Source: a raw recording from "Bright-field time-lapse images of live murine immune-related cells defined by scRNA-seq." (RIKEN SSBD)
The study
Single live mouse cells were filmed in bright field, then isolated by an automated cell picker and profiled by single-cell RNA sequencing, which gave each cell its type. One set covers three cell lines (T cell, leukemia, hematopoietic progenitor); the other covers primary blood CD4+ T, CD8+ T and B cells.

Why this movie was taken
It is one of many recordings in a collection pairing label-free images with a sequencing-defined cell type; it was not chosen for any event. It shows one cell assigned to the T cell line, imaged in a mixture of the three lines (inferred from the file name). Nikon Ti2-E, 20x objective, transmitted light, one focal plane; grey level is optical contrast and depends on focus, not a reporter. 30 frames, 1 min apart, 0 to 29 min. The field is a 32 x 32 µm crop, enlarged 4x to 0.08 µm per pixel, so fine detail is interpolated; contrast is fixed. The crop appears re-centred on the cell in each frame (inferred), so travel cannot be read. No treatment or control is recorded; medium, temperature and substrate are unknown.

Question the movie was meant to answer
What do the outline, size and internal texture of this live cell look like over 29 min, and do they change?

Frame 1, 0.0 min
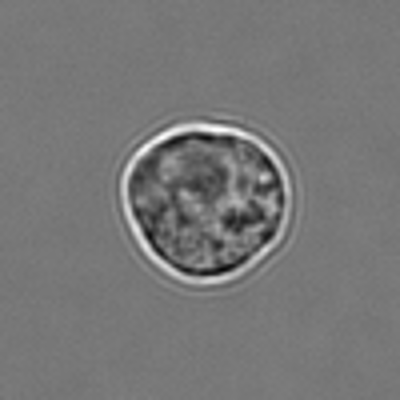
The system is a single living mouse T-line cell, a cultured lymphoid cell assigned its identity afterwards by sequencing its RNA. Such a cell typically packs a large nucleus into a modest amount of cytoplasm holding mitochondria, vesicles and ribosome-rich material. Its shape is set by an actomyosin cortex beneath the membrane: in other lymphocytes, even cortical tension rounds the cell, while local actin assembly or contraction makes protrusions and blebs. The recording asks how stable outline, size and interior are in a cell left undisturbed, so that appearance can be paired with transcriptional identity.

At the start the cell is compact and apparently intact, with a continuous, sharply refracting edge and no visible uropod, lamellipodium or bleb. It measures about 13 µm across, large for a resting blood T cell but plausible for a cycling line. Gently flattened stretches and blunt corners along the outline suggest that cortical tension is not perfectly uniform. The interior is heterogeneous: a broad, smoother area on one side could be nucleus, and the coarser granules elsewhere are probably organelles and vesicles, but unlabelled contrast at one focal plane cannot settle either. Nothing here indicates division or death; a single frame cannot show whether the cortex is active.

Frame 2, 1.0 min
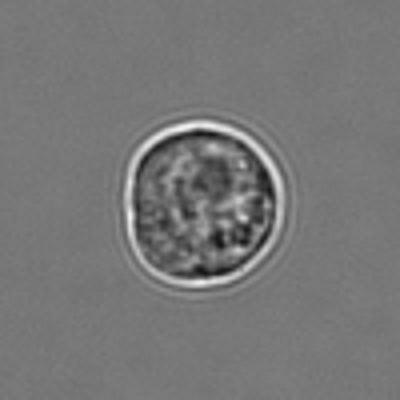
The cell has probably turned within the minute while also reshaping, without clear change in size. A clockwise turn of roughly 20-25° carries the flattened edge and, approximately, the coarse dark cluster and the smoother rounded patch to where they now lie. It is not the only reading: a turn of 10° or less with a sideways shift of the interior by about half a micrometre fits the organelles equally well, and the bright granule near one edge does not follow the larger turn. A loosely attached cell could roll passively in moving medium, or its own cortex could drive the turn; two frames cannot distinguish these, nor rotation from a tilt.

Rotation does not explain everything. The blunt corner has softened and the granules near it have a different pattern, so the cortex has probably relaxed locally and some organelles have moved, although tilting through the single focal plane would also alter the texture. The edge remains continuous, with no bleb or sustained protrusion, and the cell looks intact. The smoother patch may belong to the nucleus, but its identity remains unsettled.

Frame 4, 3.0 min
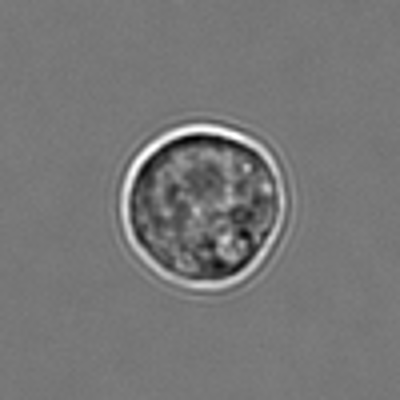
The cell's cortex keeps remodelling, while the turning of the first minute has largely stopped. The smoother rounded patch and the small bright granule beside it hold nearly the same places, so passive rolling cannot easily explain the changing outline. At 2 min the periphery is more angular, with several flattened stretches; by 3 min much of it has rounded again, though the edge beside the coarse granules remains flattened. Shifting local actomyosin tension probably drives this, without clear change in size or any bleb.

The coarse granules regroup next to that edge while the patch barely moves, suggesting local movement of vesicles or other organelles. Some of their light-dark switching could come from small shifts in focal depth, so no fusion or new vesicle can be claimed. The patch, only about 3 µm wide, is too small to be the whole nucleus of such a cell; a nucleolus within it is possible but unproven.

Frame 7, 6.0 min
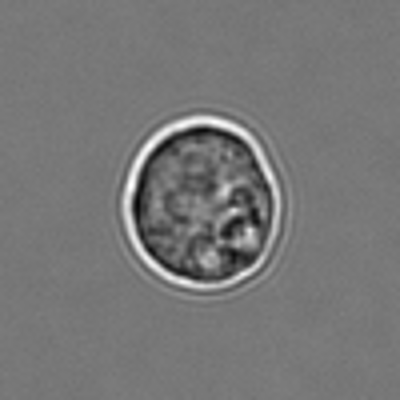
The cell loses its near-round symmetry and becomes a slightly elongated ovoid, mostly between 4 and 6 min. It lengthens from about 13 to 14 µm and narrows to about 12.5 µm, so its projected area hardly changes; this is reshaping rather than growth or swelling. One flank has flattened while the pole beyond it stays smoothly rounded, probably because cortical actomyosin tension has become uneven around the cell. A tilt of an already asymmetric cell could contribute.

Inside, the coarse, strongly refracting granules, more centrally spread at 4 min, now crowd one side below the flattened flank, leaving a broad, finer-textured region opposite. That division would fit organelles packed beside a large nucleus, though no nuclear boundary is clear. The small smooth patch can no longer be followed with confidence, so my earlier suggestion that turning had largely stopped is weakened: out-of-plane rolling may continue. Early polarisation is possible, but there is no uropod or leading edge.

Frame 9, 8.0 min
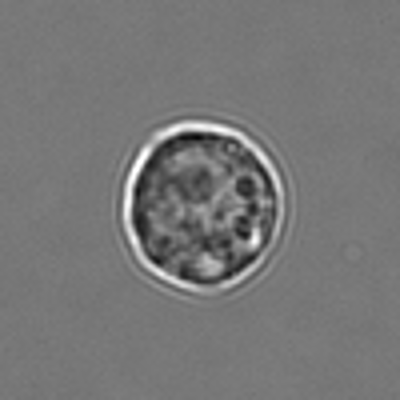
The cell's cortex keeps shifting where it is flat and where it is curved, without committing to an axis of polarity. The flank that flattened by 6 min has rounded out again by 7 min, while new shallow facets and a blunt corner appear elsewhere by 8 min. The cell remains slightly oval, at roughly 13.7 by 12.8 µm, so size has not clearly changed. Two bright inclusions stay near the same edges throughout, which argues against substantial rolling in this interval and favours local cortical remodelling, probably by actomyosin. The early polarisation I considered at 6 min now looks less likely.

The coarse material beside the former flat flank resolves into separate round bodies, the clearest about 1.5 µm across. They could be vesicles, endolysosomes or lipid droplets; a small focal shift could reveal them without any new formation. A darker rounded patch persists in the finer-textured region at 7 and 8 min, compatible with a nucleolus inside a large nucleus, though still unproven.

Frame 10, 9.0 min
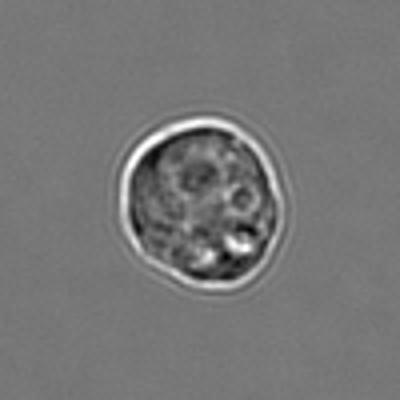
The cell's cortex deepens its irregularity without changing the cell's overall size. The shallow facet on the flank near the coarse bodies becomes a longer, straighter stretch that may dip slightly inward, and a second slight bend appears on the side beside the clearest round body. The pole between them stays rounded, as if cytoplasm is held between two stiffer or more contracted patches of cortex. Local actomyosin contraction probably explains this; no bleb or protrusion forms.

The clearest round body shifts by about 1 µm and now shows a paler centre and bright rim, while the nearby bright inclusion broadens into a crescent. Several structures move in a roughly clockwise sense but by unequal amounts, so a small turn or tilt probably combines with local organelle movement. The changed rims could be focal, and do not show swelling or fusion. The darker patch, about 3 µm across, stays nearly in place and looks better defined, modestly strengthening the nucleolus reading.

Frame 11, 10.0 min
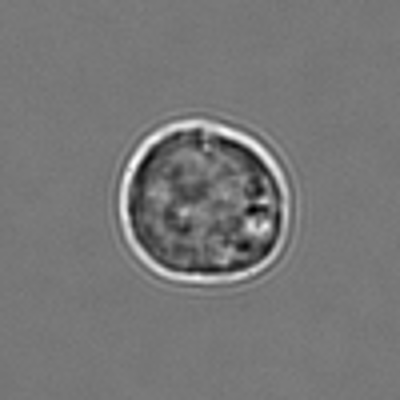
The cell body turns counterclockwise by roughly 25°, carrying cortex and interior together. The small granule at the blunt corner and the bright crescent both shift by about 25°, and the most flattened flank and the rounded corner beside it reappear turned by 20-25°. That facet therefore outlasts a minute as a feature of the cortex. The slight inward dips and the second bend, beside the round body, mostly smooth out, probably as local tension eases. This turn is opposite in sense to the small one at 9 min, so the cell may be rocking on a loose attachment rather than rolling steadily; medium flow or cortical activity could drive it.

The round body turns less and ends about 1 µm nearer the edge, suggesting tilt or local organelle movement. The dark patch becomes fainter and more diffuse, which fits a shift in depth and leaves the nucleolus reading unsettled. The cell, about 13.5 by 13 µm, shows no clear size change, bleb or protrusion.

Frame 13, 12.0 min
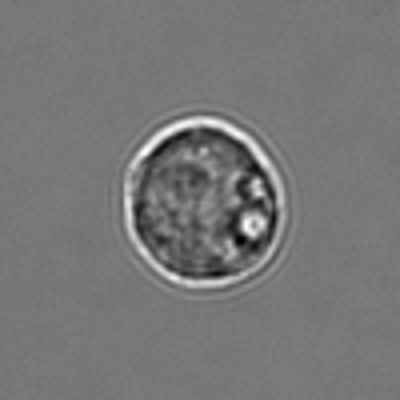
The cell's cortex reshapes the body while the interior stays nearly in place. The long axis swings by about 40-50° in two minutes, and the cell is nearly round in between, at 11 min. It goes from about 14.0 by 12.9 µm to about 13.7 by 12.7 µm, so it is never more than 10% longer than wide and its projected area hardly changes. The bright inclusions and small granule barely turn around the cell, so a rigid in-plane turn cannot explain this. The flat edge at 10 min bulges outward by 11 min, then new facets form on either side of the opposite pole, probably as local actomyosin tension is redistributed.

At 12 min, the flank away from the bright inclusions has a blunt corner, with a smooth pale strip about 1 µm deep beneath a fainter edge. This could be a shallow bleb, cytoplasm pushing membrane off the cortex, but tilt could mimic it.

The crescent resolves into a ring about 2 µm wide, as a vesicle or lipid droplet moving in depth would. The dark patch sharpens again at 11 min with a darker centre, keeping the nucleolus reading plausible.

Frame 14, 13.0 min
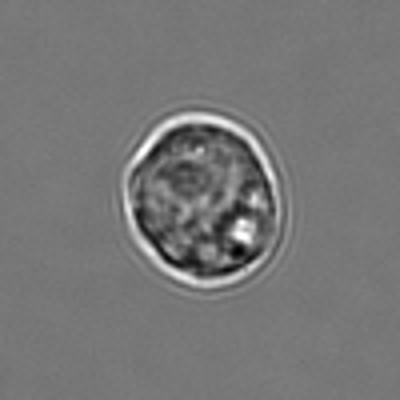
The cell's cortex makes the outline more angular, while the organelles beneath one flank move relative to the rest of the interior. The flanks on either side of the blunt corner straighten, so the corner sharpens, and the opposite upper flank flattens too. The cell is now about 14 by 12.5 µm, without clear change in projected area. Uneven actomyosin tension probably drives this reshaping.

The ring-like body shifts about 1 µm clockwise around the cell, hardly changing its depth beneath the edge, and loses its dark centre. The neighbouring bright inclusion moves a similar distance the same way, so the pair turns by about 15°. The small granule near the far pole moves slightly the other way and the far half of the interior barely turns, so a rigid in-plane turn cannot account for it all; local transport, cortical squeezing or tilt could.

Where the ring-like body lay, a smooth, pale zone over 1 µm deep now lies beneath a fainter edge. It could be organelle-poor cytoplasm filling a shallow bleb, or a tilted edge. The similar strip at the blunt corner persists without clearly growing, so neither is a definite bleb. The dark patch stays nearly in place.

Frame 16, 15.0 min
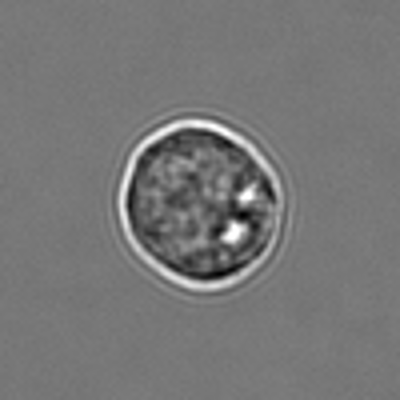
The cell's cortex eases back toward a rounder body, and the interior probably tilts beneath it. The blunt corner softens by 14 min and its pale strip is gone, so any bleb there was small and short-lived, or only a tilted edge. A slight point at the upper pole at 14 min has blunted a little by 15 min. The flank above the bright inclusions keeps the facet it had at 13 min, slightly less flat each minute, so one stretch of cortex holds its shape while the others relax. The cell measures about 13.2 by 13.8 µm, without clear change in projected area, so local actomyosin tension is probably being redistributed rather than volume changing.

The small granule near the upper pole can no longer be picked out from 14 min, and the dark patch fades and seems to drift toward the cell centre. Both would fit a small out-of-plane roll, leaving the nucleolus reading unproven. The two bright bodies stay neighbours and end roughly 0.5-0.7 µm further from the edge, so the fainter, organelle-poor edge beyond them persists without bulging. Their changing brightness could be depth alone, not fusion or swelling.

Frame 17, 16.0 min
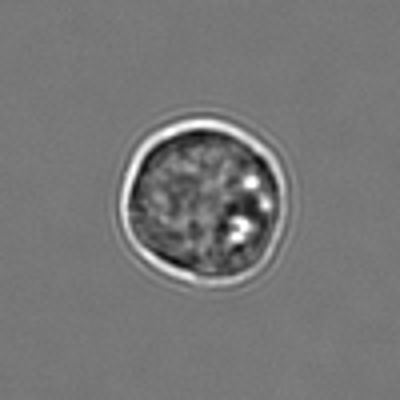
The cell's membrane probably pushes out very slightly along the lower flank beside the bright bodies, a weak candidate for a shallow bleb. That flank, gently curved at 15 min, now bows more sharply, while the flank next to it flattens. The bulge stands out by only a few tenths of a micrometre relative to that neighbour, about the finest detail this recording resolves. The edge is fainter toward the lower pole, and the strongly refracting edge of the neighbouring flank ends there at a small step. Such a step would fit membrane lifting locally off the actomyosin cortex, with cytoplasm filling the gap. A tilted edge fits as well, and no distinct neck forms. The facet above the bright bodies partly rounds out, while the overall size, about 13.2 µm, is unchanged.

Of the two bright bodies, the upper now appears as two separate spots, one close to the edge, and the lower becomes a crescent open toward the cell centre. Vesicles or droplets separating, or moving in depth, could do this; it does not show division of a vesicle. The dark patch is too diffuse to follow, so the nucleolus reading gains no support.

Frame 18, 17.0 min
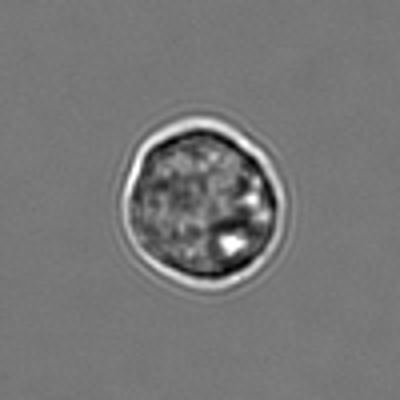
The cell's cortex tightens along several flanks at once, and the possible bleb beside the bright bodies is largely drawn back. That flank straightens, its bowing is nearly gone, and much of its edge regains strong contrast; a smaller step remains near the lower pole. In blebs of other cells, actin reassembles under the detached membrane and myosin retracts it within a minute or two, so the timing fits, although a tilt back would look similar. Shallow inward dips form on both upper flanks, leaving the pole between them more pointed, probably through local contraction. Size shows no clear change.

The bright bodies move together by about 1-1.3 µm clockwise around the cell, while dark spots in the lower interior and the upper facet barely turn. Local transport, cortical squeezing or a tilt is therefore likelier than rigid in-plane rotation. The lower crescent becomes a compact bright body and another small spot appears above the upper ones; focal depth could explain both without fusion or new vesicles.

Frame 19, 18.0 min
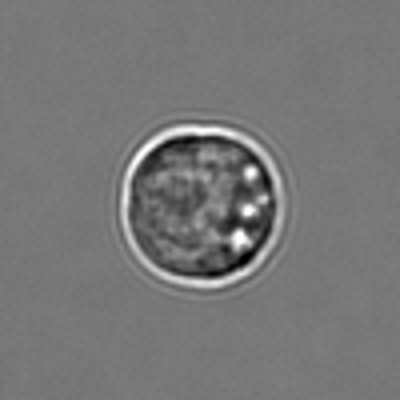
The cell's cortex relaxes from its angular state into the roundest outline for several minutes, probably because the local contractions on the upper flanks have eased and tension has evened out. Both dips fill in and the pointed pole between them withdraws, so the length falls from about 13.7 to 13.1 µm while the width stays near 13.0 µm. That is mainly redistribution of shape, with no clear loss of volume. A small dimple now marks the former pole, and the slight step near the lower pole persists, so the cortex is still not uniform; no bleb forms.

The bright material beside the flank resolves into four compact bodies, the lowest smaller than before and the uppermost brighter. The lowest body and the spot nearest the edge seem to shift about 0.5-1.5 µm counterclockwise, partly reversing the last movement, though one-minute gaps make matching uncertain. Vesicles or droplets changing depth would explain this without fission. The broad darker central patch is again discernible, but no nuclear boundary is secure.

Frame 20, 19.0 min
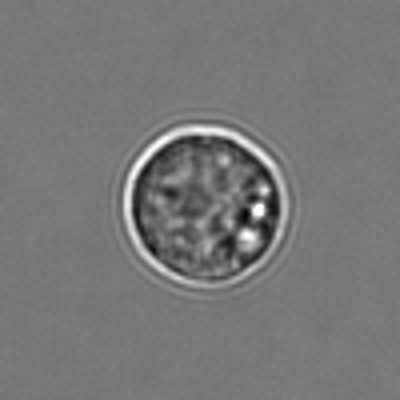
The cell's cortex stiffens or contracts again on one flank while evening out elsewhere, so the near-round state lasts only about a minute. The upper flank on the side of the bright bodies straightens into a facet ending at a blunt corner, as the dimple at the former pole and the step near the lower pole largely smooth away. The cell stays about 13 µm across, so local actomyosin tension is probably shifting without a volume change; no bleb forms.

The two main bright bodies each move roughly 0.5 µm, the upper one toward the edge and the lower mostly around the cell. The lower broadens to about 2 µm with a dimmer lower part. The bright uppermost body is no longer in its place: it may have lost focus, moved down beside the others, or become the fainter spot nearer the upper pole. The whole interior looks coarser and the central dark patch is fragmented, so a small out-of-plane tilt or focal shift is likely, and fusion or vesicle loss cannot be inferred.

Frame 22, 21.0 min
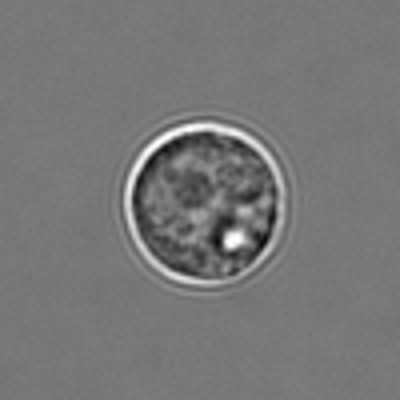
The cell rounds up again as its cortex relaxes the facet beside the bright bodies, probably because local actomyosin tension evens out. That flank is curved by 20 min. At 21 min the body is nearly circular, about 12.9 by 13.0 µm, within measurement scatter of before, leaving a faint step near the upper pole and a slightly flattened lower flank. No bleb or protrusion forms.

The interior barely moves in the first minute, then shifts clockwise by roughly 15-20° in the second. The far half of the interior moves with the bright-body side, so the cell body probably turned; the outline is too round to show whether the cortex turned too. At 20 min the bright bodies still line the edge, the lowest now ring-like. By 21 min one compact bright body lies just over 1 µm away, mostly clockwise around the cell and about 0.4 µm deeper, and the upper ones are dim or lost. It is probably the lowest body, carried round and refocused, although an upper one that moved farther cannot be excluded, and fusion cannot be claimed.

The dark patch sharpens into a rounded area about 3 µm wide, shifted clockwise by about 0.5 µm, as the same turn would carry it. Its return after fading suggests a lasting structure, keeping a nucleolus plausible but unproven.

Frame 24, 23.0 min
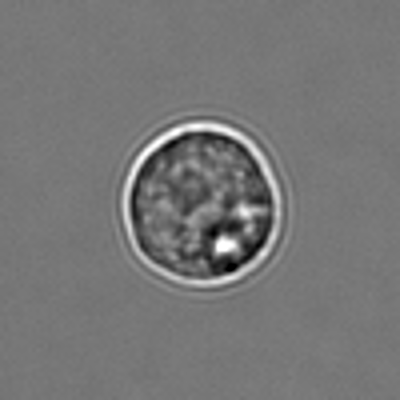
The cell's cortex holds the round shape through 22 min, then tightens unevenly again. By 23 min the upper flank on the side of the bright bodies has straightened clearly and the side opposite flattens slightly. The cell measures about 12.6 by 13.1 µm, no clear size change, so actomyosin tension is probably shifting again; no bleb or protrusion forms.

The compact bright body persists and shifts about 0.7 µm clockwise around the cell by 22 min, then slightly back and outward. The dim material above it returns by 22 min as a bright streak about 2.5 µm long reaching almost to the edge, so some upper bodies had probably lost focus at 21 min rather than disappeared. The streak has two bright maxima and may be several vesicles or droplets in a row. A dark spot appears between the bright body and the edge, perhaps another body at a different depth or an optical fringe.

The bright-body side fits a turn of about 12° by 22 min, partly undone by 23 min. The dark patch barely moves, but it lies so close to the cell centre that such a turn would hardly shift it. It is still distinct at 22 min and then blurs. A small rocking turn, slight tilt or local organelle movement could each explain this.

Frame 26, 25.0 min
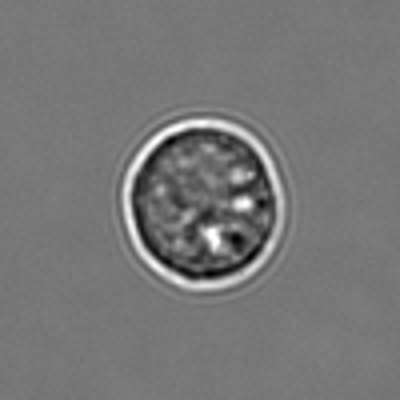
The cell's cortex yields along the lower side, where the outline bulges slightly, making another weak candidate for a shallow bleb. The cell has already lengthened by 24 min, with a blunt corner on the upper flank away from the bright bodies and a straight lower flank. By 25 min the lower pole stands out a further 0.3 µm or so, giving a body of about 12.7 by 13.7 µm with a small step beside that pole. Membrane lifting off the cortex would fit, as at 16 min, but here the edge over the bulge has not become fainter, so reshaping of cortex and membrane together, or a tilted edge, is as likely. No neck or sustained protrusion forms.

The bright bodies spread apart by 25 min. The lowest moves nearly 1 µm inward, then a similar distance clockwise, lengthening, while the streak gives way to a compact body that rises along the flank, with another appearing above it at 24 min. These opposed movements rule out a simple in-plane turn; organelle transport, cortical squeezing or changing depth could contribute. The dark patch becomes indistinct beside a smoother central area, so the nucleolus reading gains no support.

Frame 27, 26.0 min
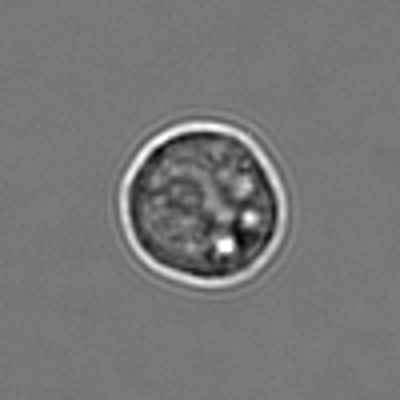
The cell's cortex draws in the longer lower end by roughly half a micrometre and tightens elsewhere, returning the body to about 13.3 by 13.1 µm without clear change in projected area. The small step beside the lower pole is gone, so any bleb there was shallow and lasted no more than a minute or two; a passing tilt remains equally possible. The upper flank beside the bright bodies and the lower flank opposite them straighten into facets, probably as actomyosin tension shifts again.

All three bright bodies move by about 1 µm toward the edge on their side, the lowest becoming compact, and the gap between the lower two narrows from about 3.6 to 2.9 µm. This partly undoes their separation. Neighbours moving together fit squeezing of the cytoplasm or a tilt better than directed transport of single organelles.

A rounded area about 3 µm wide, outlined by a dark rim, emerges in the finer-textured region. It could be the earlier dark patch at another depth, but its paler interior leaves the nucleolus reading unsettled.

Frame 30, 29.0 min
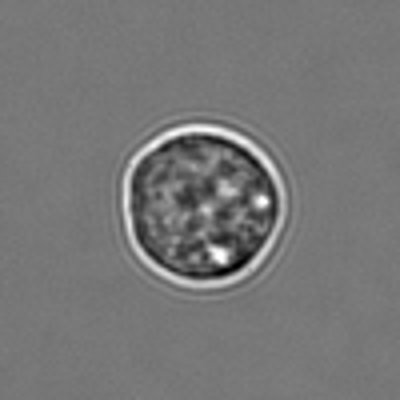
The cell's cortex keeps trading facets without settling into a polarised shape. The lower pole points slightly at 27 min and rounds by 28 min as the flank beside the bright bodies straightens. By 29 min a blunt corner stands on the opposite upper side. The cell, about 12.9 by 13.3 µm, shows no clear size change, bleb or protrusion.

The two main bright bodies separate from about 3 to 5 µm by 28 min, unless the upper one there is a different body coming into focus. Both then move about 1.3 µm clockwise, the rest of the interior goes with them, and the straight flank shifts the same way, so the cell body turns by 15-20°. A weak corner already present at 28 min lies where this turn would carry it to the new corner, so the cortex may have sharpened an existing bend rather than made another. The interior coarsens from 28 min and the dark-rimmed area breaks up at 29 min, probably through tilt, so the nucleolus remains unproven.

Over 29 min the cell keeps a diameter near 13 µm and an intact edge, without division or visible death. Its cortex reshapes within minutes, probably by shifting actomyosin tension, while its internal texture depends partly on orientation and focus.

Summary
This mouse T-line cell probably holds its compact form through tension in the actomyosin cortex beneath its membrane, with organelles packed around a large nucleus whose boundary stays unseen. The cell may have turned in the first minute, became ovoid by 6 min, and by 9 min had strongly flattened flanks. At 10 min the whole body turned counterclockwise by about 25°; smaller clockwise turns of 15-20° followed at 21 and 29 min. Its long axis swung by 40-50° at 10-12 min, corners sharpened at 13 min, and it rounded at 18 min and again at 21-22 min before facets returned at 23-29 min. Slight bulges at 16 and 25 min, only a few tenths of a micrometre high, reversed within a minute or two, as shallow blebs or passing tilts would. Strongly refracting bodies, probably vesicles or lipid droplets, lay on one side from about 6 min and were brightest at 9 min and from 12 min on; they shifted by 0.5-1.5 µm per minute and varied in brightness, partly through depth. No division, visible death or sustained protrusion occurred. Cortical activity is inferred, because no actin or myosin was labelled and turning or tilting of the whole cell also moved its features.

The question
The movie answers partly. The outline is clear: the cell has a continuous edge and stays near-round, but its facets and corners change within minutes (compare 9, 15, 21 and 29 min). Size is also fairly clear: the mean diameter stays between 12.9 and 13.4 µm, without a lasting trend. The cell is slightly smaller in outline at 21 min than at 0 min, but that is within the scatter from edge reading, tilt and focus, and volume cannot be measured from one plane. Texture certainly changes in appearance, from diffuse coarse material at 0 min to bright bodies at 9, 15, 21 and 29 min, while the half without bright bodies fluctuates in coarseness without a clear trend. Whether the organelles themselves changed, or only their position and depth, is unresolved. One cell cannot define its type.

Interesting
1. The cortex keeps making and erasing facets without choosing a front. This could mean fluctuating actomyosin tension without stable polarity. I am confident of the reshaping, but only moderately of the cause. Two other T-line cells in the collection reshape more strongly than this one, while a leukemia-line cell keeps a smooth round outline, so the facets are unlikely to be an optical effect common to all cells. Filming labelled F-actin and myosin, with and without blebbistatin, in 3D would separate contraction from rolling.

2. The bright bodies stay largely in one half of the cell from about 6 min, despite local jostling and turns of the whole cell that later reverse. They may be endolysosomes or lipid droplets clustered near the centrosome, or simply displaced by the nucleus. The one-sidedness is fairly secure, their identity is not. LysoTracker, a neutral-lipid dye, and nuclear and centrosome labels would test this, and nocodazole would show whether microtubules hold them there.

3. A dark patch about 3 µm wide recurs in the finer-textured region, notably at 9 and 21 min. It may be a prominent nucleolus, which would fit high ribosome production in a growing line; in HeLa cells the nucleolus does differ in refractive index from the surrounding nucleoplasm (PMC6679011). My confidence is low, because it blurs repeatedly and may not be one structure. Fibrillarin labelling with a DNA dye and a focal series would settle it.

